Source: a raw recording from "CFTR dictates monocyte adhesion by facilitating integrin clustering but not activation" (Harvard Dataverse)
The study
The authors ask what part the chloride channel CFTR, mutated in cystic fibrosis, plays in monocyte adhesion, and how it relates to integrins, the cells' adhesion receptors. Monocytes were filmed under flow with or without the chemokine CCL2 and with 0, 10 or 50 µM CFTR inhibitor.

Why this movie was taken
It is one field of many, recorded on three experiment days to compare these conditions. Here there is no CCL2 (inferred from the folder label) and 50 µM inhibitor (compound and timing not recorded). Monocyte source is not recorded; other folders use human blood monocytes. The paper describes a chamber coated with P-selectin and ICAM-1. Greyscale is transmitted light with DIC-like relief; nothing is labelled, so integrins cannot be seen. Dark bands at top and bottom appear to be channel walls. Flow runs right to left (inferred). 30 raw frames, 0.1 s apart (inferred), 0 to 2.9 s; about 0.97 µm per pixel (inferred). Shear stress and time since flow began are unknown, and density differs between fields. 'Adherence' names the assay, not each cell's behaviour. Nothing is recorded as added during the movie.

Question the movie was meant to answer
How do monocytes treated with CFTR inhibitor, without CCL2, behave on the coated surface under flow?

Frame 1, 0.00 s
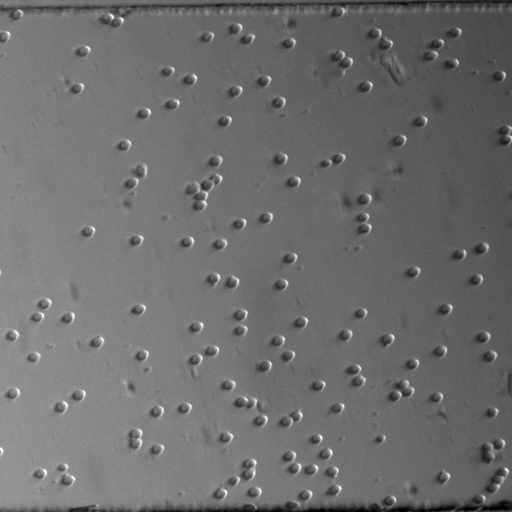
Monocytes leave the bloodstream in steps, and this chamber rebuilds the first ones. P-selectin on the surface binds PSGL-1 on the cell's microvilli through bonds that form and break quickly, so a cell can tether and roll under flow. ICAM-1 offers a firmer hold to the β2 integrins LFA-1 and Mac-1, but in resting monocytes these are mostly bent and bind weakly. Normally a chemokine such as CCL2 signals through its receptor to extend and activate them, turning rolling into arrest. Here CCL2 is absent and CFTR is inhibited, so the test is whether loss of chloride channel activity alone changes how firmly the cells hold. If CFTR normally restrains integrin activation, more cells should stop; if not, most should roll or detach.

At this moment roughly a hundred or more monocytes lie in the focal plane near the coated floor, mostly single, with some pairs and small clusters where cells may have caught one another. Nearly all are compact and round, with no obvious spreading or leading edge, so they have not visibly begun to crawl. Round shape fits rolling, early arrest or simple settling equally well; only displacement over the next frames can separate these.

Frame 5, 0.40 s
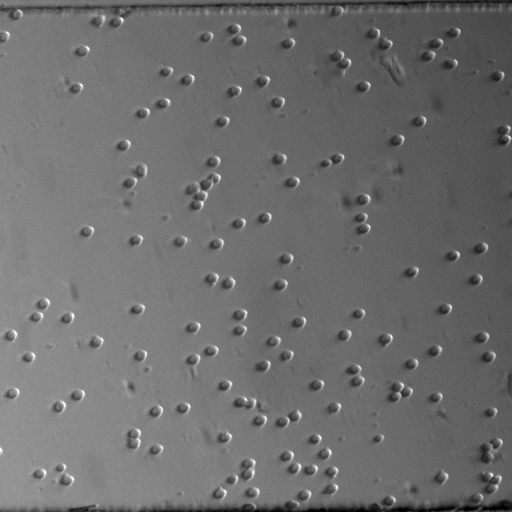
Most of these monocytes are rolling very slowly, not arrested. Over 0.4 s the typical cell creeps only about 1 µm downstream, and half cover 0.6–1.6 µm, while debris on the floor stays put. This is cell movement at about 2–4 µm/s and not drift of the field. A cell carried freely beside the wall would normally go far faster, so adhesive bonds are probably braking them. New bonds presumably form at the front as old ones break at the back, with P-selectin–PSGL-1 the likeliest pair. Integrin binding to ICAM-1 could add drag: in neutrophils, P-selectin binding alone can partly activate LFA-1 [PMC9025114].

A minority lurch 5–9 µm, at different moments from one another: one near the upper wall holds, then blurs and jumps about 5 µm within 0.1 s and slows again. That stop-and-go motion suits the loss of load-bearing tethers followed by recapture; in rolling neutrophils, breakage of one tether causes such a microjump [PMC4928115]. In a trio near the lower wall, the upstream cell lifts out of focus and slips about 14 µm past its neighbours. A few cells barely move and may be arrested, but 0.4 s is too short to tell. Cells remain round, and most keep moving despite the CFTR inhibitor.

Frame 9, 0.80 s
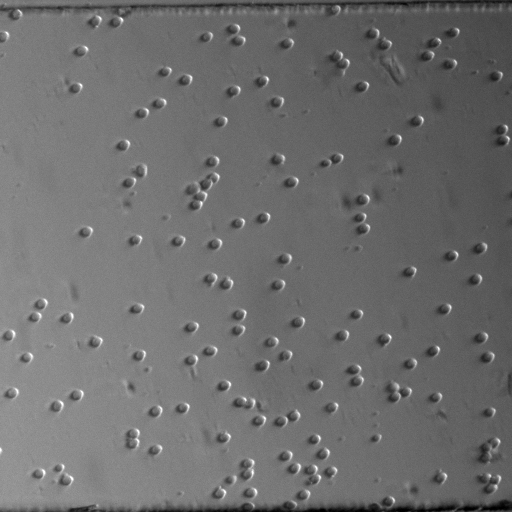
The monocytes keep rolling at about the same slow pace, which suggests bonds at each cell's leading edge form about as fast as those behind break. The typical cell again creeps about 1 µm downstream, and the faster ones cover 3–4 µm. Such differences could come from how many P-selectin bonds each cell holds, or from cell size. About half shift 1 µm or less, so small displacement alone does not mark arrest; only a handful show no movement at all.

Large slips are rarer now, but one ends in loss. Near the lower wall, a single cell vanishes between 0.4 and 0.5 s, leaving a streak about 100 µm long downstream, so its bonds failed and the flow carried it off. In the same 0.1 s, another cell there blurs and jumps about 15 µm, then comes back into focus beside a neighbour, nearly 20 µm from where it held. It also crosses the stream by several micrometres, so disturbed flow around nearby cells, or contact with them, may have helped its recapture. In one trio, a cell advances about 4–5 µm past its partners and loses focus, probably lifting off the floor as it pivots over them. No cell spreads, and there is no clear shift from rolling to arrest.

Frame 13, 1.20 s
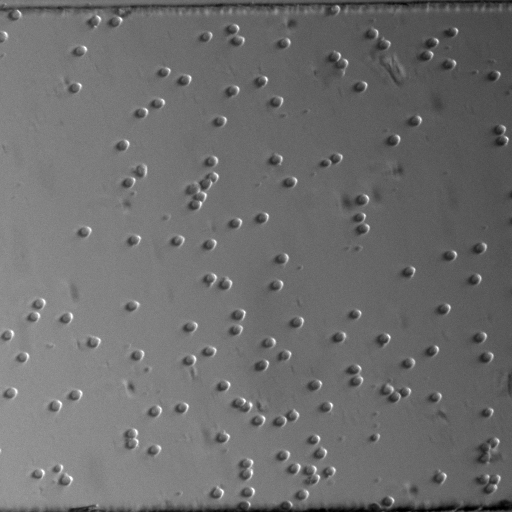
The population keeps rolling, and some cells go faster: a few single monocytes cover about 4–5 µm, several times the typical 1 µm, in a run of short steps rather than one jump. They may hold fewer simultaneous P-selectin–PSGL-1 bonds, so each break lets them advance further while new bonds still keep them at the wall.

Neighbours also redirect cells. The lifted trio member drops back into focus and moves about 4 µm in the first 0.1 s, then creeps, as if it regained contact with the floor after pivoting over its partner. In a pair, the upstream cell holds until the last 0.1 s, then begins to swing around the other. Near the lower wall, a small cell perched between neighbours blurs and is gone by 0.9 s, and a faint streak roughly 100 µm long extends downstream from its place. Its bonds failed, and the flow swept it away at more than 1,000 µm/s if the streak formed within one frame, several hundred times the rolling speed. This shows how strongly the bonds slow the cells that stay.

Many cells again shift 1 µm or less, which slow rolling explains as well as arrest does. Two enlarged cells have not moved measurably since the start, the best candidates for arrest. Which receptor holds them remains unknown, and no cell spreads.

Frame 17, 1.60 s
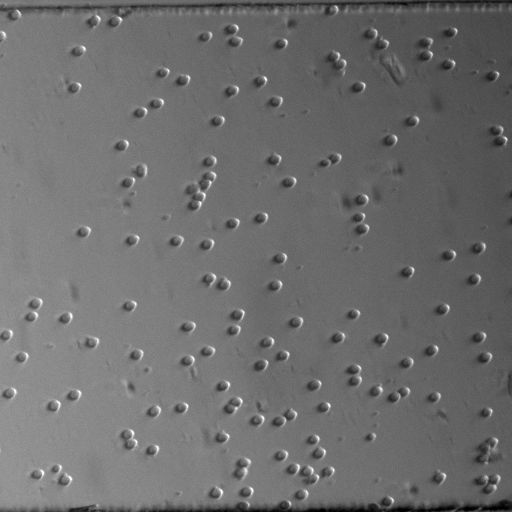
The monocytes still roll on bonds that break and reform, and the largest slips now happen at cell–cell contacts. In one trio, the downstream cell pulls away and travels about 10 µm. It covers roughly 5 µm in the first 0.1 s while blurring, then slows as it comes back into focus. That suggests it lifted slightly when its holds failed, then formed new bonds with the floor.

Nearby, the upstream member of a pair creeps, then swings past its partner in the last 0.2 s, blurring as it goes. It moves about 15 µm in all and ends downstream but still beside its partner, which moves only about 3 µm and may act as a pivot. In other leukocytes, L-selectin on one cell can bind PSGL-1 on another; that could happen here, but simple crowding would also deflect a cell. Near the lower wall, one member of an adjoining pair blurs at 1.5 s and slips about 5 µm, so its hold is weakening.

The typical single cell still creeps about 1 µm, and roughly half stay within that distance. Without a chemokine signal, rolling persists despite the inhibitor, and the truly immobile group, only a few cells, shows no obvious growth.

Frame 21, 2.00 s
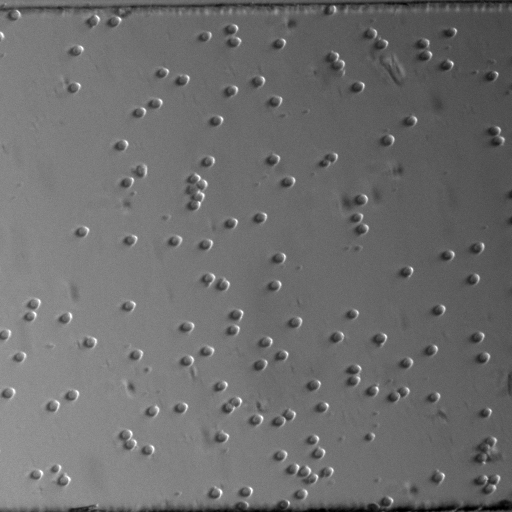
The cluster members differ in how well they hold. In the five-cell chain, the most upstream monocyte blurs, then within about 0.2 s passes over or around its neighbour and lands on the downstream side, roughly 14 µm away. The cell it passed moves about 4 µm, while the other three shift only 1 µm or so. They probably bear the load and shelter the moving cell from flow, helping it regain contact, though cell–cell bonds could also have caught it.

Contact does not guarantee holding. Near the lower wall, an adjoining pair slips slightly in the first 0.1 s, then fades to a faint blur with a streak about 150 µm long stretching downstream, and by 1.9 s it is gone. Both cells detached together and were swept off at more than 1,000 µm/s, perhaps because few bonds held the pair against their combined drag. Another faint streak crosses the upper part of the field from the upstream side between 1.7 and 1.8 s, more than 200 µm per frame. It is probably a cell carried in the stream that never bound.

Elsewhere the typical monocyte creeps about 1 µm, a few singles cover about 4 µm, and the immobile few stay put. Rolling still dominates, and no cell spreads.

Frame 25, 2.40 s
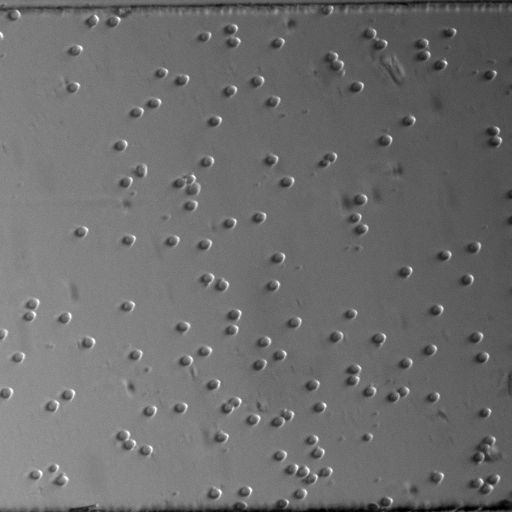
The monocytes' cell–cell contacts prove unstable: the five-cell chain holds until about 2.2 s, then comes apart within roughly 0.2 s. Several members blur together and one lands probably about 20 µm downstream of its old place, beyond the others. The member next to the chain's end fades at 2.3 s, and a streak runs downstream from exactly its place, then extends more than 150 µm along the same line to the field's edge at 2.4 s. This cell almost certainly detached and was carried away at over 1,000 µm/s, which explains why only four bodies remain. The end cell, left without its neighbour, advances only about 3 µm. The enlarged member keeps its place throughout. Probably the failure of one cell's bonds shifted drag onto its neighbours, some of whose own bonds then gave way.

Single cells slip in two ways. One blurs and jumps about 5 µm in the first 0.1 s, then creeps again, as if recaptured by new bonds. Two others cover about 6 µm in several steps of up to 3 µm, suggesting faster bond turnover without full release. The typical cell still rolls about 1 µm, the immobile few stay put, and none spreads, so inhibitor-treated cells show no visible shift toward arrest.

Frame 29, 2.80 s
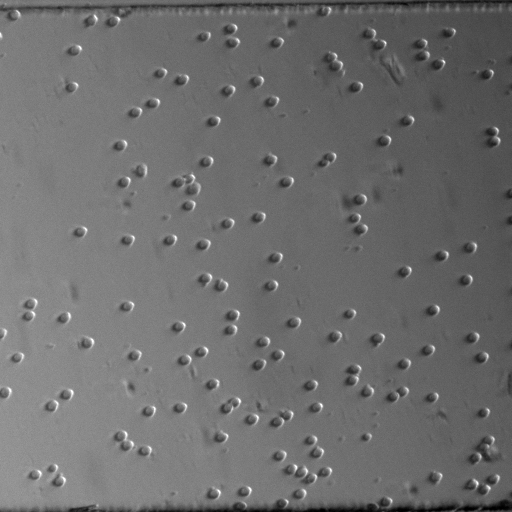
The monocytes settle into steady slow rolling: this interval shows no long slip and no clear detachment, so bond formation seems to keep pace with breakage in nearly every cell. The typical cell creeps about 1 µm downstream, while the fastest cover about 4–5 µm.

Cluster members still hold unequally. In a trio near the lower wall, the leading cell moves about 5 µm, the next about 3 µm and the third less than 1 µm, so the group loosens. The enlarged body left by the broken chain does not move measurably, and no second cell emerges from it, in keeping with the missing member having been carried off by the flow. The cells that landed beside it hold together and creep slowly, so new bonds have stabilised what remains of the group.

Over 2.8 s, inhibited monocytes without CCL2 mostly roll, with a very small immobile minority and no visible spreading. Whether CFTR inhibition changes that minority needs the untreated fields.

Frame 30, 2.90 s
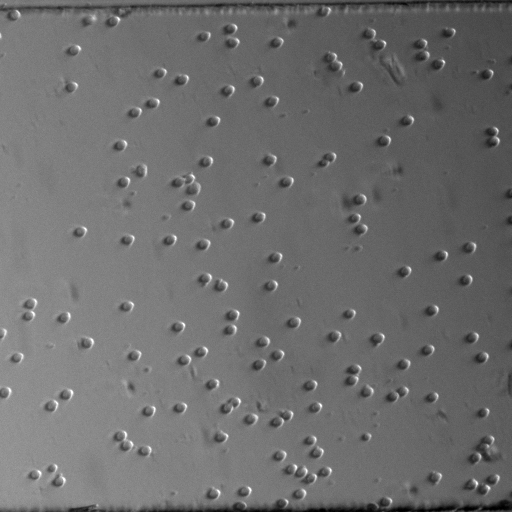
The monocytes keep rolling in this last 0.1 s, but one shows how quickly adhesion can begin to fail. Near the upper wall, a single cell that was sharp at 2.80 s turns faint and blurred and shifts about 2 µm downstream, while the cell beside it stays crisp. It has probably lifted off the floor as its last load-bearing bonds broke. This is the same cell that blurred and jumped at 0.2 s and was then recaptured, so one monocyte can release and rebind repeatedly. The movie ends before it shows whether new bonds recapture the cell again or the flow carries it off.

Elsewhere, cells advance about 0–1 µm, in keeping with the earlier slow rolling, and pairs and clusters keep their arrangement. One frame is too short to tell arrest from slow rolling. To the end, then, CFTR-inhibited monocytes without CCL2 mostly roll on reversible bonds, stay round, and sometimes slip or detach; the inhibitor's own effect can be judged only against untreated fields.

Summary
In this chamber, P-selectin on the floor probably binds PSGL-1 on the monocytes through short-lived bonds, braking the cells without stopping them. Integrins binding ICAM-1 could hold them more firmly, but no CCL2 is present to activate them fully. In neutrophils, rolling on P-selectin can itself partly activate LFA-1 [PMC9025114], so weak integrin drag is possible. From 0 to 2.9 s most monocytes roll slowly, typically about 1 µm per 0.4 s (2–4 µm/s), while debris on the floor stays put. This steady pace suggests that new bonds replace broken ones.

Some holds fail. Cells slip 5–20 µm within a few tenths of a second and slow again, probably through recapture. Five cells are lost: one near the lower wall at 0.5 s, a small cell at 0.9 s, an adjoining pair at 1.8 s, and a member of the five-cell chain at 2.3 s. Each loss leaves a streak running downstream. The longer streaks imply more than 1,000 µm/s, several hundred times the rolling speed, which shows how much the bonds slow the others.

The chain's enlarged member kept its place from 0 to 2.90 s while its neighbours moved or left. No cell visibly spreads.

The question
Partly answered. Without CCL2, monocytes treated with 50 µM inhibitor mostly roll: the median cell advances about 9 µm in 2.9 s, and half cover 7–12 µm. Only about three cells of some 140, including the enlarged chain member, do not move measurably and look arrested. Slips and losses throughout show that many holds are reversible.

Other fields from the same day show no obvious inhibitor effect without CCL2. Median advance was about 8 µm in two untreated fields and 7–11 µm in two further inhibitor fields. Cells moving 2 µm or less made up roughly 5–15% without inhibitor and 2–13% with it, so fields vary as much as conditions. One field with CCL2 and inhibitor had roughly 16%. These few fields at unknown shear cannot exclude a modest effect. Related work reports that CFTR-deficient monocytes fail to cluster integrins although they activate them, and so adhere poorly [PMC13685610]; such a defect could stay hidden without a chemokine.

The movie cannot show which receptor acts. That needs receptor blocking, known shear, fields with CCL2 but no inhibitor, and longer recordings to test lasting arrest.

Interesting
The largest slips and most losses involve touching or close cells: the small cell, the pair and the chain member. Touching cells may share drag or lift one another off the floor. Yet touching and isolated cells advance about equally overall, and isolated cells also make 3–5 µm jumps, so I am only moderately sure of the pattern. Comparing slip rates per cell at different densities, with L-selectin or PSGL-1 blocked, could separate cell–cell binding from crowding.

Two of the stillest cells look larger than their neighbours. They could be partly activated, another leukocyte type, or two overlapping cells. My confidence is low. Staining for CD14, CD16 and extended β2 integrin, with an integrin block, would test this.

Rolling distance varies widely, from about 4 to 17 µm in 2.9 s, but a cell's speed in the first half only weakly predicts its speed in the second. Chance bond breakage may therefore explain much of the spread, with PSGL-1 number, microvilli, cell size or uneven coating adding a smaller lasting difference. I am fairly sure of the spread, not its cause. Longer tracking of cells labelled for PSGL-1 over a mapped coating could separate these.

